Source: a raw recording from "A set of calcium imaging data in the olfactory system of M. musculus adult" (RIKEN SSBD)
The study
In vivo two-photon GCaMP imaging of sensory neurons, their axon terminals in glomeruli, and mitral/tufted (M/T) cells, comparing activity during nasal airflow and during odors at several dilutions.

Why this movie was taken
It is one trial of a concentration series (butyric acid and 'Hex' at 1:300 and 1:900, plus a no-odor blank). Here: 'Hex' (hexanoic acid or hexanal) 1:300, inferred from the file label. The mouse is tracheotomized, with artificial sniffing, one cycle per 0.6 s (inferred). GCaMP3 reports calcium in M/T cells, probably dendrites in glomeruli (inferred). Both panels show the same 509 x 24 µm strip, 0.66 µm per pixel. Top: gray fluorescence, fixed contrast. Bottom: dF/F against the mean of 48-53 s, 4 µm blur; black no change, red +30%, yellow +80%, white +150% or more, blue -25%, cyan -50%. 207 frames, 0.106 s apart, each the mean of 3 scans, cover 48.0-69.8 s of a 73 s recording. Odor times are not recorded; onset near 55 s is inferred from other sampled trials, offset unknown. No motion or bleaching correction; detector offset not subtracted.

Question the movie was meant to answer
Does the M/T calcium signal change around the inferred odor time, where along the strip, in which direction, and is it related to the sniff cycle?

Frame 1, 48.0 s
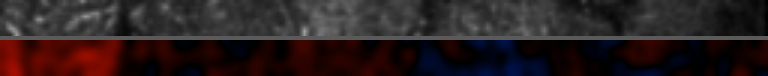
The mouse's mitral and tufted (M/T) cells are at work before the inferred odor onset. Sensory axons carrying one receptor type converge on a glomerulus, where they release glutamate onto M/T dendrites, while periglomerular and granule interneurons inhibit these cells. GCaMP3 reports the resulting calcium, so a rise suggests more excitation and a fall less ongoing activity, probably through inhibition. Bright, fine processes fill patches tens of micrometers wide with dark gaps between them, as expected if the strip crosses several glomeruli, though one plane cannot prove those borders.

The tracheotomy lets a pump draw air through the nose every 0.6 s. In other work, airflow alone drives sensory axons in about half of glomeruli (reviewed in PMC13116878), and M/T cells often fire in step with sniffing. The trial asks whether hexanoic acid or hexanal changes that activity, and in which patches.

The system is not silent or uniform now. The roughly 80 µm patch at one end, bounded by a dark gap, stands about 13% above its own 48-53 s mean, up to 18% in places. A central patch is about 4% up, the patch beyond it about 2% down, and the rest lie near their means. The end patch may be at an active sniff phase or in a slower spontaneous rise; one frame cannot separate these, and tissue movement could contribute.

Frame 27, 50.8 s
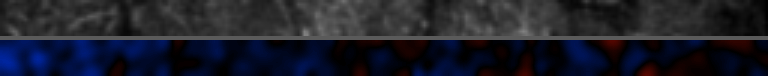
The M/T cells' calcium is swinging up and down before the inferred odor onset, and different patches do so at different moments. The end patch falls from about 13% above its mean to 6% below it within 0.4 s, then returns to highs of 6-8% at 48.6, 49.3, 49.8 and 50.4 s, and is about 8% low now. That rules out the slow spontaneous rise as the main explanation.

The highs come every 0.6 s, the inferred sniff period, so airflow-driven sensory input probably paces these dendrites. The central patch swings by a similar amount and leads the end patch by about 0.1 s. The patch beyond the center runs nearly opposite, with highs of 4-8% at 48.3, 48.8, 49.5 and 50.1 s, when the end patch is low. It may receive later sensory input, or local inhibition may delay its activity.

The processes and dark gaps hold their places, and the opposite signs rule out a uniform brightness change. Any odor effect must therefore be judged against this ongoing rhythm, at matched sniff phases.

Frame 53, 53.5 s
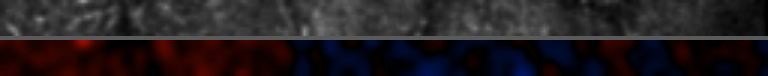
The M/T cells are still cycling before the inferred odor onset, and at 53.5 s the end patch and its neighbor across the dark gap are both raised, by roughly 5%, while the middle patches sit about 2% low. This is another active sniff phase, not an odor response. The end patch peaks at 51.1, 51.6, 52.2, 52.9 and 53.4 s, and the neighbor is raised at both 51.7 and 53.5 s, three cycles apart, which strengthens the case for airflow pacing.

Individual sniffs differ: the end patch peaks at only 4% at 51.6 s but 8% at 53.4 s. The patch beyond the center peaks at 51.3 and again after 53.1 s, about 0.25 s later in the cycle than the end patch. The patches therefore follow a staggered order within each sniff, central first, then end and neighbor, then the patch beyond the center, perhaps from different input delays or local inhibition.

At 52.1 s the whole strip shifts by about 1.3 µm and gains and losses sit side by side, so that single moment reflects tissue movement.

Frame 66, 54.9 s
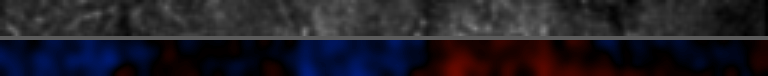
The M/T cells show no distinct odor response yet: the pattern at 54.9 s, just before the inferred onset, closely repeats the one at 53.7 s, two inferred sniff cycles earlier. Both times the end and central patches sit about 5-7% below their means while the patch beyond the center is raised by about 6-7%. The end patch peaks at 53.4, 54.0 and 54.6 s and its neighbor about a tenth of a second later, a steady 0.6 s rhythm.

The end patch drops from 8% above to 6% below its mean within about 0.3 s. That is within reach of the reporter: calcium leaves GCaMP3 with a half-time of about 0.13 s at 37 °C (PMC4630588), so a small swing at this pace can survive. Its fine processes keep their positions and sharpness between high and low moments and change brightness together, which favors rhythmic calcium over movement through the focal plane, though a small axial contribution cannot be excluded.

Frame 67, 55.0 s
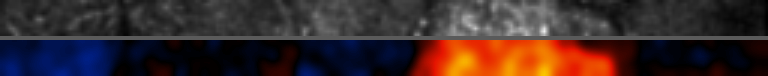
The M/T cells in the patch beyond the center now show the first change that clearly exceeds the earlier rhythm. Within about 0.1 s their calcium climbs from roughly 6% to 46% above the mean, 35-60% in different parts of the core and about 30% in a weaker shoulder toward the far end, across some 115 µm with steep edges. The same fine processes brighten in place, which favors a real calcium rise over movement, and GCaMP3 can rise this quickly although it decays more slowly.

The timing fits the inferred odor onset. Odorant-activated sensory axons are probably releasing glutamate in one glomerulus, or two adjoining ones, and driving a burst in the M/T dendrites there. The rise builds on a phase when this patch was already raised, so the odor may be arriving with a sniff; whether it persists or repeats will test that.

The response is local: the end patch stays about 8% low, the central patch moves back toward its mean, and the far end does not change. The end patch's dip was already present, so it is not evidence of odor-evoked inhibition.

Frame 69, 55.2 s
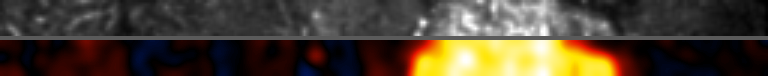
The M/T dendrites in the responding patch keep gaining calcium: within 0.2 s the core rises from about 46% to 110% above its mean, reaching about 130% on the side next to the shoulder, and the shoulder itself reaches about 60%. This is far beyond their earlier rhythmic swings. The larger step comes first and the next is half as large, so the rise is slowing, though GCaMP3's own kinetics smooth the timing of the underlying firing. The same processes and bright spots brighten in place, so tissue movement cannot be the main cause.

The active zone spreads little while its signal climbs, to about 135 µm. Glomeruli in the adult mouse have a median diameter near 78 µm (PMC12686850), so this fits glutamate released by odor-activated sensory axons within one large or, more likely, two adjoining glomeruli, perhaps amplified by excitation among the M/T dendrites sharing each glomerulus, rather than a wave spreading between them.

The end patch meanwhile recovers from its dip to slightly above its mean, at its expected sniff phase, and the other patches stay near theirs. No odor-evoked lateral inhibition is evident yet, although a small fall would be hard to detect here.

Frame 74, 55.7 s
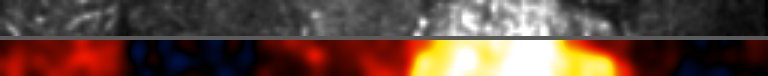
The odor-responding M/T dendrites take a second step up. The core's calcium holds near 110% above its mean, dips to about 100% at 55.4 s, then climbs again from 55.5 s to about 130% at 55.7 s; the side next to the shoulder reaches 150%, where the scale saturates. This rise starts about one inferred sniff cycle after the first. Each inhalation is therefore probably delivering a fresh volley of sensory input, while slow GCaMP3 decay and continuing activity bridge the gap; two steps are suggestive, not proof.

The second step is uneven. The shoulder toward the far end reaches only about 75%, which supports two adjoining glomeruli, or dendrites with different drive.

The end patch dips by 55.5 s and reaches about 19% at 55.7 s, more than its usual 5-8% highs before the odor; in the no-odor trial it also makes rises of this size, so this need not be an odor response. The central patch and the tissue between it and the responding patch rise to about 13% and 19%, clearly beyond their earlier swings, perhaps from weak odor-driven input. The end patch's neighbor stays 1-3% low, too small a dip to show lateral inhibition.

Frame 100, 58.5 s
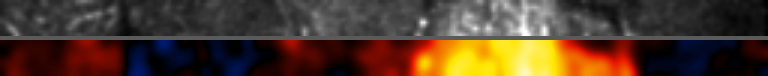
The odor-driven M/T dendrites now fire in a clear train of pulses, one per inferred sniff. The core peaks at 55.7, 56.4, 57.0, 57.6 and 58.2 s, at about 130, 126, 124, 119 and 111% above its mean, and falls to 94, 90, 88, 84 and 77% in between, the last at 58.5 s. Sensory axons are probably releasing glutamate with each inhalation, and GCaMP3 only partly decays between volleys. Highs and lows both shrink slowly, perhaps through receptor adaptation or inhibition of transmitter release; in other mice, sniff-triggered M/T calcium responses also decline with sniff number (PMC3610170). The borders stay fixed, and the shoulder pulses with the core at about half its size.

The pulses peak about 0.27 s earlier in the cycle than this patch's own pre-odor rhythm, so odor input probably leads its airflow response.

The end patch pulses near the same moments, to 25-30%, but it does so without odor too. Its neighbor sits 2-4% low and its sniff swing shrinks to less than half its pre-odor size, although the neighbor keeps swinging in the no-odor trial. That hints at suppression, perhaps lateral inhibition.

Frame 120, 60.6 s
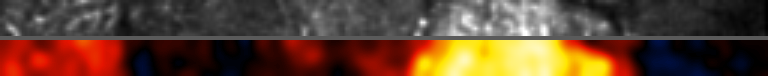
The odor-driven M/T dendrites keep pulsing with each inferred sniff while the response slowly runs down. The core peaks at 58.8, 59.4, 60.0 and 60.6 s at about 107, 106, 98 and 96% above its mean, with lows near 74% at 59.1 and 59.6 s and 64% at 60.3 s, and the shoulder pulses with it. A rebound of some 30% within 0.3 s after each low needs fresh calcium entry, so sensory axons are probably still releasing glutamate with each inhalation. The peaks have lost about a quarter of their height since 55.7 s, which supports adaptation of the sensory neurons or growing presynaptic inhibition; bleaching alone is unlikely because the end patch's peaks do not decline.

The end patch rises close to the same moments, with peaks growing from about 16 to 26%. This fits shared airflow timing more than a separate odor burst.

Its neighbor stays mostly 1-3% low with little of its pre-odor swing, touching its mean near 59.4 and 60.6 s. Any lateral inhibition is therefore weak. The far end is also nearly still and 1-2% low; its small sniff rhythm has flattened, more than in the no-odor trial.

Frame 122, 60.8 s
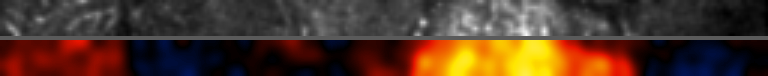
The odor-driven M/T dendrites are coming off a pulse. Over 0.2 s the core slides from about 96% to 67% above its mean, and the shoulder falls with it, from about 55 to 35%. The processes stay in place and the borders hold. This probably marks a gap between sniff-driven volleys, when sensory axons release less glutamate and calcium is cleared. The fall matches the earlier gaps in timing and depth, and GCaMP3 can follow it, so one trough does not show that the odor has ended.

The end patch loses nearly half its signal, from about 26% to 15%, as it has after each earlier peak. Its neighbor slips from its mean to about 2% low, and the weakly raised tissue beside the core fades as well. These patches share the timing of the sniff and the strip does not shift, so a common pause in airflow-linked input is the simplest reading. The neighbor's dip is too small to be evidence of lateral inhibition by itself.

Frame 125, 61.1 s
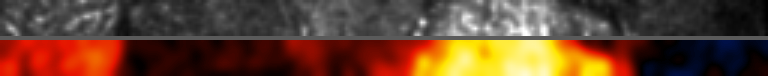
The odor-driven M/T dendrites are entering another pulse, so the lull after 60.6 s was a gap between volleys and not the end of the response. The core bottoms near 59% above its mean at 60.9 s, brightens to about 76% at 61.0 s, and reaches 92% at 61.1 s. That is about one inferred sniff after the previous high, as expected if the sensory axons still release glutamate with each inhalation, and slightly lower than that high, in line with the slow run-down. The shoulder climbs too, and the responding zone keeps its borders.

The end patch bottoms near 9% at 60.9 s, then reaches about 31%, mostly in the last 0.1 s. Its neighbor turns from about 3% below to 5% above its mean in that same step, its first clear sniff-phase rise since the odor began, which argues against complete or steady lateral inhibition there. The far end changes little, which rules out a uniform brightness change.

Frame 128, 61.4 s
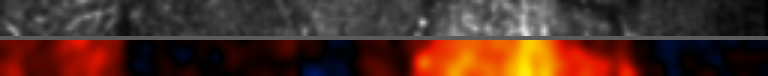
The odor-driven M/T dendrites leave another pulse and sink lower than in the recent lulls. The core slips from its 92% peak to 84% at 61.2 s, then drops within 0.2 s to about 49% above its mean, with one band beside the shoulder still near 75%. The shoulder falls to roughly 25%. The low comes about one inferred sniff after the 60.8 s decline, so it fits a gap in glutamate release from the sensory axons. It is below any earlier trough since 55.1 s, which could mark weakening drive or odor offset, but the next sniff must decide.

The core loses about 40% of its signal in 0.2 s, a pace compatible with GCaMP3's release of calcium plus clearance by the dendrites. The end patch loses about half of its 35% rise in the same time, as it does after each peak. The neighbor merely returns from about 6% to 1% above its mean, so this is not lateral inhibition.

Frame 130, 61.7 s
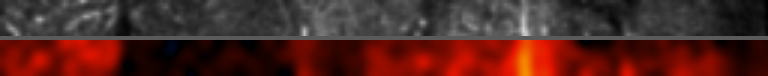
The odor-driven M/T dendrites miss their next pulse, the best sign so far that the odor response is ending. One inferred sniff after the 61.1 s rise, the core keeps falling, from about 49% to 22% above its mean, and only the band beside the shoulder holds near 50%. The end patch instead turns up slightly, from about 14 to 19%, so airflow probably continues while the odorant-activated sensory axons release less glutamate. The 61.4 s low now looks more like the start of this decline than an ordinary gap between volleys, though one missed pulse could also be a weak sniff.

The smooth halving in about 0.25 s fits clearance of calcium through GCaMP3, and the opposite change in the end patch argues against a uniform shift.

The far end jumps from its mean to about 10%, twice its largest pre-odor swing, just as the core's pulse fails. Sniff-driven input may be returning there, or these cells may be released from weak inhibition. The central patch and the tissue beside the core also rise briefly, to about 9-16%, as they did at this phase during the odor.

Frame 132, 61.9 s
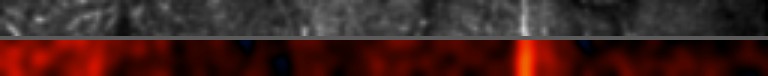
The odor-driven M/T dendrites return almost to their pre-odor level, which strengthens the case that the response is ending. Most of the core falls from about 22% to 7% above its mean within 0.2 s, with no recovery in either frame. The end patch stays near 18-19%, so odor-driven glutamate release has probably dropped while airflow input continues, though the next sniff must confirm this.

The exception is a narrow band, about 10 µm wide, along a bright process that crosses the strip beside the shoulder. It holds near 40%, up to 48% in places, and the part of the core between it and the shoulder keeps about 20%. The tissue does not shift, and the same process lags in the 1:900 trial, so this is probably a dendrite that clears calcium slowly or still receives input.

The central patch, the tissue beside the core and the far end lose part of their 61.7 s rise together. That shared swing fits sniff timing better than lasting release from inhibition.

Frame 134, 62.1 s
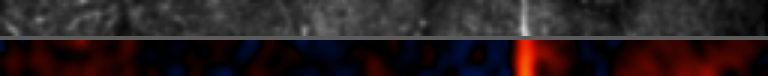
The odor-driven M/T dendrites finish their return to baseline: outside the bright band, the core slips from about 7% above its mean to 2% below it. Sensory axons have probably stopped delivering extra glutamate, and calcium has been cleared. The slight undershoot is no larger than the pre-odor swings.

The end patch falls from about 18% to near 4%, two inferred sniffs after its 60.9 s low, so this is probably a trough in the continuing airflow rhythm. The core would be low at this phase too, so the next inhalation remains the real test of odor offset.

The narrow band hardly fades, holding near 37% while the core beside it dips below its mean. Its position is unchanged, so slow clearance or continuing local input is the likely reason. The part of the core between the band and the shoulder keeps about 14%. The far end drops to about 2% and then rises again to 7% in the last 0.1 s, perhaps the start of a second sniff-timed rise.

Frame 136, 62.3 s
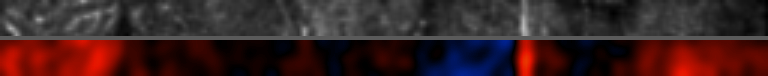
The odor-driven M/T dendrites miss a second pulse, so the odor response has probably ended while airflow continues. The end patch climbs from about 4% to 20% above its mean, two inferred sniffs after its 61.1 s rise, but the core sinks to about 7% below its mean. During the odor these patches rose together; now the core is low when the end patch is high, as at this phase before the odor. Odor-activated sensory axons have probably stopped releasing extra glutamate.

The undershoot could mean reduced firing, perhaps through post-odor inhibition, but a dip of this size still lies within the pre-odor range. The narrow band fades to about 28%, and the part of the core between it and the shoulder to about 10%.

The far end reaches about 15% and holds there for two frames, one inferred sniff after its 61.7 s rise and three times its largest pre-odor swing. It was nearly still during the odor, so release from weak inhibition or a rebound of its airflow response is possible; an altered airflow at odor offset could also contribute.

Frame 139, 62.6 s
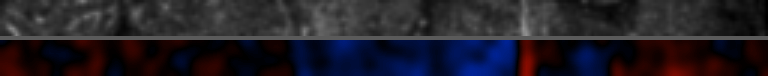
The M/T cells go through another trough of the airflow rhythm, and the odor-driven core stays depressed. The end patch holds about 20% above its mean through 62.4 s, then drops to about 3% by 62.6 s, roughly one inferred sniff after its 62.1 s low, so sniff-linked input probably continues without the odor.

The central patch and the tissue beside the core slip to about 5% below their means, joining the core at about 9% below. The central dip resembles the pre-odor troughs, and the core is already a little below its lowest pre-odor values. If its M/T dendrites followed their old rhythm they would now be recovering, but they show no turn upward. Post-odor inhibition or adapted sensory axons could hold them down.

The far end falls from about 14% to 4%. Its highs at 61.6 and 62.2 s and its lows at 62.0 and 62.6 s are each one inferred sniff apart, so this looks like the trough of a pulsed response more than its end. The narrow band fades to about 11%.

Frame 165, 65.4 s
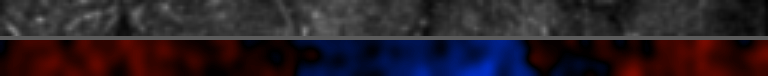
The M/T dendrites that answered the odor stay suppressed for nearly 3 s while airflow rhythms continue elsewhere. The core remains about 8-13% below its mean at every phase of the inferred sniff, and its sniff swing has almost vanished, to about a quarter of its pre-odor size. The central patch is also about 7% low, with its swing halved. The no-odor trial shows neither change and the 1:900 trial shows both, so an after-effect of the odor is likely and focus drift alone unlikely. Adapted sensory axons or lasting inhibition could cause it; in other mice, a long odor pulse leaves weaker sensory input behind it (PMC4585128).

The depression stops at the narrow band: the M/T dendrites between it and the shoulder return to their mean. The band itself fades smoothly to its mean by about 63.1 s.

The end patch peaks at 62.9, 63.6, 64.2, 64.7 and 65.4 s, one high per sniff. The far end pulses too, at 62.8, 63.4, 64.0, 64.6 and 65.1 s, from about 15% down to 8%. This is a sniff-timed rebound that wanes over several cycles, perhaps released from inhibition by the odor.

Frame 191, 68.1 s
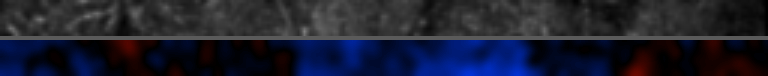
The M/T dendrites that answered the odor are still suppressed about 6 s after their response ended, while airflow keeps pacing other patches. The core stays roughly 10-14% below its mean at all phases of the inferred sniff and shows no recovery or clear rhythm. The central patch, which rose only to about 19% during the odor, lies 4-11% below its mean but still swings weakly. Suppression is therefore not confined to the strongest responder, which suggests broader inhibition or several glomeruli with adapted input. Uniform bleaching does not fit, because other patches still rise, and the M/T dendrites next to the shoulder, which responded as strongly as the core, are back at their mean.

The end patch peaks at 66.0, 66.6, 67.1 and 67.7 s, at 8-13%, and is about 1-8% low at 65.7, 66.3, 66.9, 67.5 and 68.1 s. Its neighbor follows more weakly. The fine processes stay equally sharp at highs and lows, so this rhythm is probably calcium driven by airflow.

The far end's pulses fade from about 7% at 65.4 s to 4% by 67.0 s, close to their pre-odor size, so its rebound is over.

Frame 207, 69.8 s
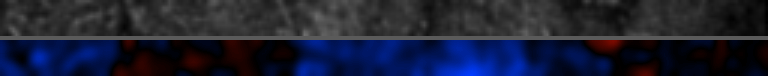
The M/T dendrites that answered the odor show no recovery by the end of the record, nearly 8 s after their response ended, while the 0.6 s rhythm continues elsewhere. The core stays about 9-14% below its mean through high and low phases alike, and the central patch remains 3-11% low beside it, still swinging weakly. Neither falls this way in the no-odor trial, whereas both do at 1:900, so an after-effect of the odor is more likely than slow focus drift. Lasting inhibition or adapted sensory axons could explain it; the movie does not separate them.

The end patch is slightly raised at 68.3, 69.1 and 69.6 s and about 8-9% low at 68.7, 69.3 and 69.8 s. Its processes dim and brighten together without losing sharpness, so the swing is probably sniff-driven calcium with little contribution from movement. Its baseline sinks a few percent, as it wanders in the no-odor trial as well.

The trial's clearest calcium signal remains the local, sniff-paced train of pulses from about 55 to 61.3 s.

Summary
Sensory axons carrying one receptor type converge on a glomerulus and excite its M/T dendrites, while local interneurons restrain them. In this tracheotomized mouse, artificial sniffing probably paces that input every 0.6 s, and GCaMP3 reports the resulting calcium.

From 48 to 54.9 s, patches of M/T processes swing by about 3-8% in every 0.6 s cycle, each at its own fixed phase. Apart from one 1.3 µm shift at 52.1 s the tissue holds still, and the end patch's processes stay equally sharp at highs and lows, so most of this is probably calcium. At 55.0 s, M/T processes across some 115-135 µm beyond the center gain calcium abruptly. The core reaches 110% above its mean by 55.2 s and 130% by 55.7 s, and over 150% beside the shoulder. The borders stay fixed, as expected if odor-activated axons drive one or two glomeruli. The core then pulses once per cycle, with peaks declining from 130 to 92% by 61.1 s, and is back at baseline by 62.1 s. Afterward it stays about 8-14% below its mean to 69.8 s and nearly loses its sniff rhythm; the central patch falls less. The far end, almost still during the odor, gives a train of waning pulses from 61.6 s.

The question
The movie answers most of it. The M/T signal clearly rises near the inferred odor onset, from 55.0 s, in one patch beyond the center with a core and a weaker shoulder, and ends at 61.4-62.1 s. The central patch rises weakly, to about 19%. The end patch's 25-35% highs are not specific to the odor, because similar rises occur in the blank. Suppression is seen in three forms: the neighbor's sniff swing falls to less than half during the odor but not in the blank; the far end flattens more than in the blank; and core and central patch stay low after the odor at both dilutions, not in the blank. The movie does not show whether inhibition causes any of these.

The sniff relation is strong. Pulses recur at 0.60 s throughout, and they peak about 0.27 s earlier in the cycle than the core's pre-odor rhythm, with the same shift at 1:900, where the response is also equally large. Airflow was not recorded, so the link to the pump rests on the matching period. Odor identity and timing are inferred, and this is one trial per condition. Percentages understate the true changes because the detector offset is included.

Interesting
1. A narrow process beside the shoulder holds about 40% at 61.9 s, when the core is near baseline, and fades smoothly by 63.1 s. It does the same at 1:900. It also marks the edge of the later depression, so it may run along a border between two glomeruli. One M/T dendrite may keep firing or clear calcium slowly. Confidence is high that its calcium outlasts the core's, low on the cause. Sparse labeling with faster volumetric imaging, or patch recording from that cell, could test this.

2. After the odor the core loses about three quarters of its sniff swing and stays low for nearly 8 s. The adjoining dendrites beyond the narrow process responded as strongly but return to their mean, so bleaching is unlikely. Adapted axons or lasting inhibition may reduce its airflow drive. Confidence is moderate to high on the after-effect, low on the cause. Axon-terminal imaging and inhibitory blockers could separate these.

3. The far end rebounds after the odor in sniff-timed pulses of up to 15%, against at most 5% before it. Rebounds of 12-15% follow both odors at both dilutions; the blank reaches only about 6%, later. These cells may be released from inhibition, or airflow may change at odor offset. Confidence is moderate on the rebound, low on the cause. Recording nasal pressure and repeating the trials with inhibition blocked could test it.

